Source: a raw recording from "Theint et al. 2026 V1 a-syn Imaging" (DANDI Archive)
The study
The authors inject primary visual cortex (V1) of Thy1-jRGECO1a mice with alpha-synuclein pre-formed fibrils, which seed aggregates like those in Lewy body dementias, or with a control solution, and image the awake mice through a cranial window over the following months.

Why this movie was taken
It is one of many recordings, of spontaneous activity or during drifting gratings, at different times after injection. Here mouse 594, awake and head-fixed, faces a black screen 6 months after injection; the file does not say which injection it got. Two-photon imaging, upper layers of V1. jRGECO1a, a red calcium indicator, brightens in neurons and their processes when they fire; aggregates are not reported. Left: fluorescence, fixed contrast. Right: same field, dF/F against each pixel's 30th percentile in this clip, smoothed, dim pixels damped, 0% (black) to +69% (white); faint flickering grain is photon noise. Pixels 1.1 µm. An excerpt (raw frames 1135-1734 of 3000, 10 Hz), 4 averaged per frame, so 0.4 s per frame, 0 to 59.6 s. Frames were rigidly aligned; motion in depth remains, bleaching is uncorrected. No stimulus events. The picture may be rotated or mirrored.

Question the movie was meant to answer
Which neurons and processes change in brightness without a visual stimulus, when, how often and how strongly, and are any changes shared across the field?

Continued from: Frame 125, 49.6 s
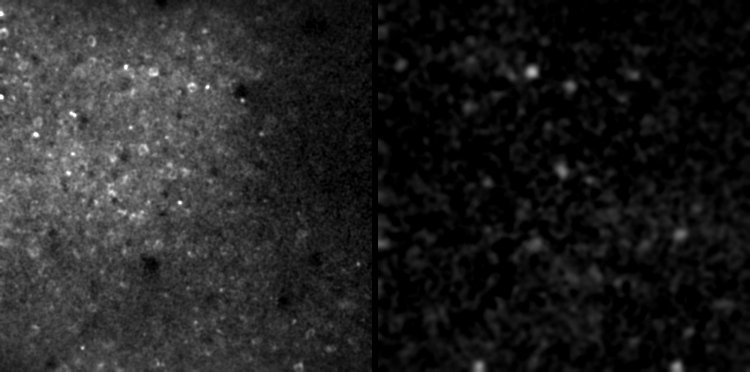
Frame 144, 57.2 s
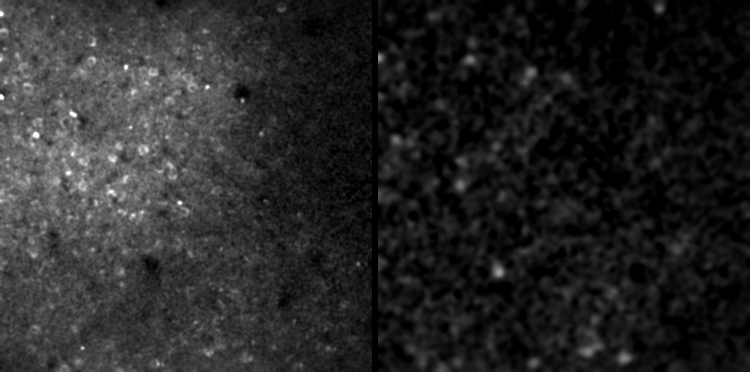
Individual neurons keep firing in turn on a background that falls and refills as a whole. The soma that surged at 49.6 s is near baseline by 50.8 s, while the ring-shaped vessel cell beside it surges. That cell's ring is visible at 53.6 s with only a trace of signal, so a spike burst explains its 50.8 s peak.

At 52.0 s almost the entire field sinks together, about 9% below its usual level in every quarter, with no site clearly raised. The puncta keep their contrast and the picture matches its average as well as at any time in the clip, so this is another shared silence rather than depth motion. The neuropil refills by 53.2 s.

A lower central soma peaks at 53.2 s and weakens at 53.6 s, when a pair of adjacent cells near one corner surges; the pair is gone by 54.8 s. The brighter one's ring was already visible before, and remains afterwards, without raised signal. Two cells near one edge rise at 55.2 s. The neuropil dips by about 5% at 56.0 s, most on the better-sampled side, and returns by 57.2 s with modest scattered sources.

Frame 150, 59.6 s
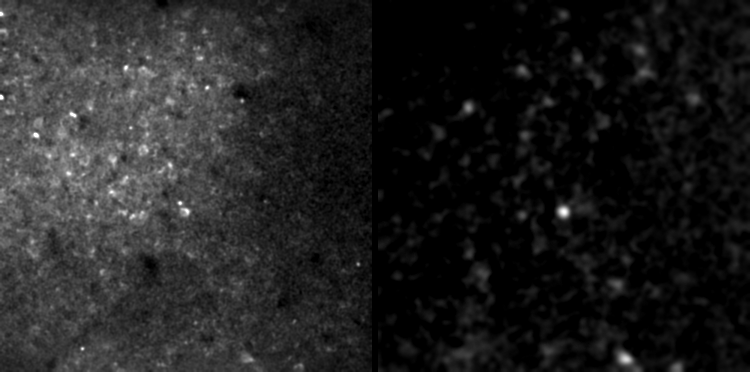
A small group of neurons fires almost together, the clearest coincidence since the busy period of 36.8-46.4 s. Four somata, two of them adjacent, surge at 58.8 s over a neuropil glow of about 5%, and a fifth on the sparser side joins them. Three of the four have fired before: the soma near the vessel many times, the central cell at 15.6 and 22.0 s and one of the pair at 12.0 s. The adjacent pair fades in place to a trace by 59.6 s, and small bodies were visible there earlier without raised signal. The central cell lasts to 59.2 s and is gone by 59.6 s; the one nearest the vessel falls steeply at 59.2 s. All these declines fit brief bursts and jRGECO1a's fast decay.

Activity then passes to others. An edge cell, weakly raised at 57.2 s, surges at 59.2 s and dims. A soma beside a steady punctum, whose ring was in view at 57.2 s without signal, surges at 59.6 s; its decay is not recorded.

Shared recurrent input could have recruited the group. The puncta lose about a fifth of their contrast at 58.4-58.8 s, so a small depth shift accompanies the event and may exaggerate it. The neuropil falls by almost a tenth at 59.2 s.

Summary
Upper-layer V1 neurons fire without patterned input when recurrent, thalamic or arousal-related drive brings them to threshold. Calcium enters, jRGECO1a brightens, and the signal fades fast: the half-decay in V1 of this type of mouse was 0.11-0.18 s under anaesthesia (PMC6181368), so a burst can vanish in one 0.4 s frame, and signals lasting a second imply continued spiking. For the first 36 s activity was sparse, about five raised sites per frame, and passed among scattered cells, with strong transients at 12.0-13.2, 15.2, 22.0, 24.4, 27.6, 28.0-29.2 and 35.6 s and a small group at 8.0 s. From 36.8 to 46.4 s the network was busiest, with about 13 raised sites per frame and up to 33 at 37.2 s. The neuropil then swung across the whole field, from up to 14% above its usual level at 37.2 s to 9-12% below at 42.0, 44.4, 47.2 and 52.0 s, when nearly all somata fell silent. After 46.8 s sparse firing resumed, with a group at 58.8 s. The tissue did move in depth at 5.2-5.6 s, and less at 0.8, 30.4, 36.8, 39.6-40.8 and 58.4-58.8 s.

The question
The movie answers most of it. Individual somata change separately: a typical transient loses about 60% of its peak in one frame, some last 1-2 s, and the strongest exceed the +69% display ceiling. Of 133 sites with at least one clear transient, 19 had three or more. The most active, a soma near the large vessel, had ten (6.0, 7.6, 13.2, 22.8, 25.6, 26.8, 28.8, 38.0, 45.6 and 58.8 s); the ring-shaped cell beside it fired at 28.0, 29.2, 46.0 and 50.8 s, and that cell's upper neighbour at 40.4 and 45.2 s. One minute is too short for reliable rates. Neuropil changes are shared across the field. Inert puncta do not dim and brighten with them, as they would with laser power or absorption, and at 42.0, 44.4, 46.8-47.2 and 52.0 s the picture stays steady, so movement does not explain those troughs. More somata are active when the neuropil is high. In other work V1 neuropil activity is likewise highly coherent over at least 200 µm (PMC5519560). Processes are hardly resolved, with a probable dendrite at 39.2 s. No effect of injection can be judged.

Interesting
First, the neuropil swings grow between 36 and 52 s, with successive main peaks 2-3.6 s apart, then shrink. This may be a change of arousal or cortical state, perhaps with the body movement that shifted the tissue at 36.8 s. A shared neural signal is likely; its source is a guess. Other recordings of the dataset show field-wide swings of similar size, so they are not special to this mouse. Record pupil, locomotion and local field potential together.

Second, adjacent neurons sometimes fire together or in succession (28.8-29.2, 53.6 and 58.8 s), but close pairs in this clip are no more correlated than close patches of neuropil, so local wiring is not needed to explain it. The full recording, compared with time-shuffled traces, would be a stronger test.

Third, long-lived puncta stay bright at the same sites from 0.0 to 59.6 s without matching dF/F. They are probably indicator in lysosomes, known in Thy1-jRGECO1a mice (PMC6181368), or lipofuscin. Test with emission spectra, LAMP1 staining and indicator-negative littermates; phospho-synuclein staining would test any link to aggregates.

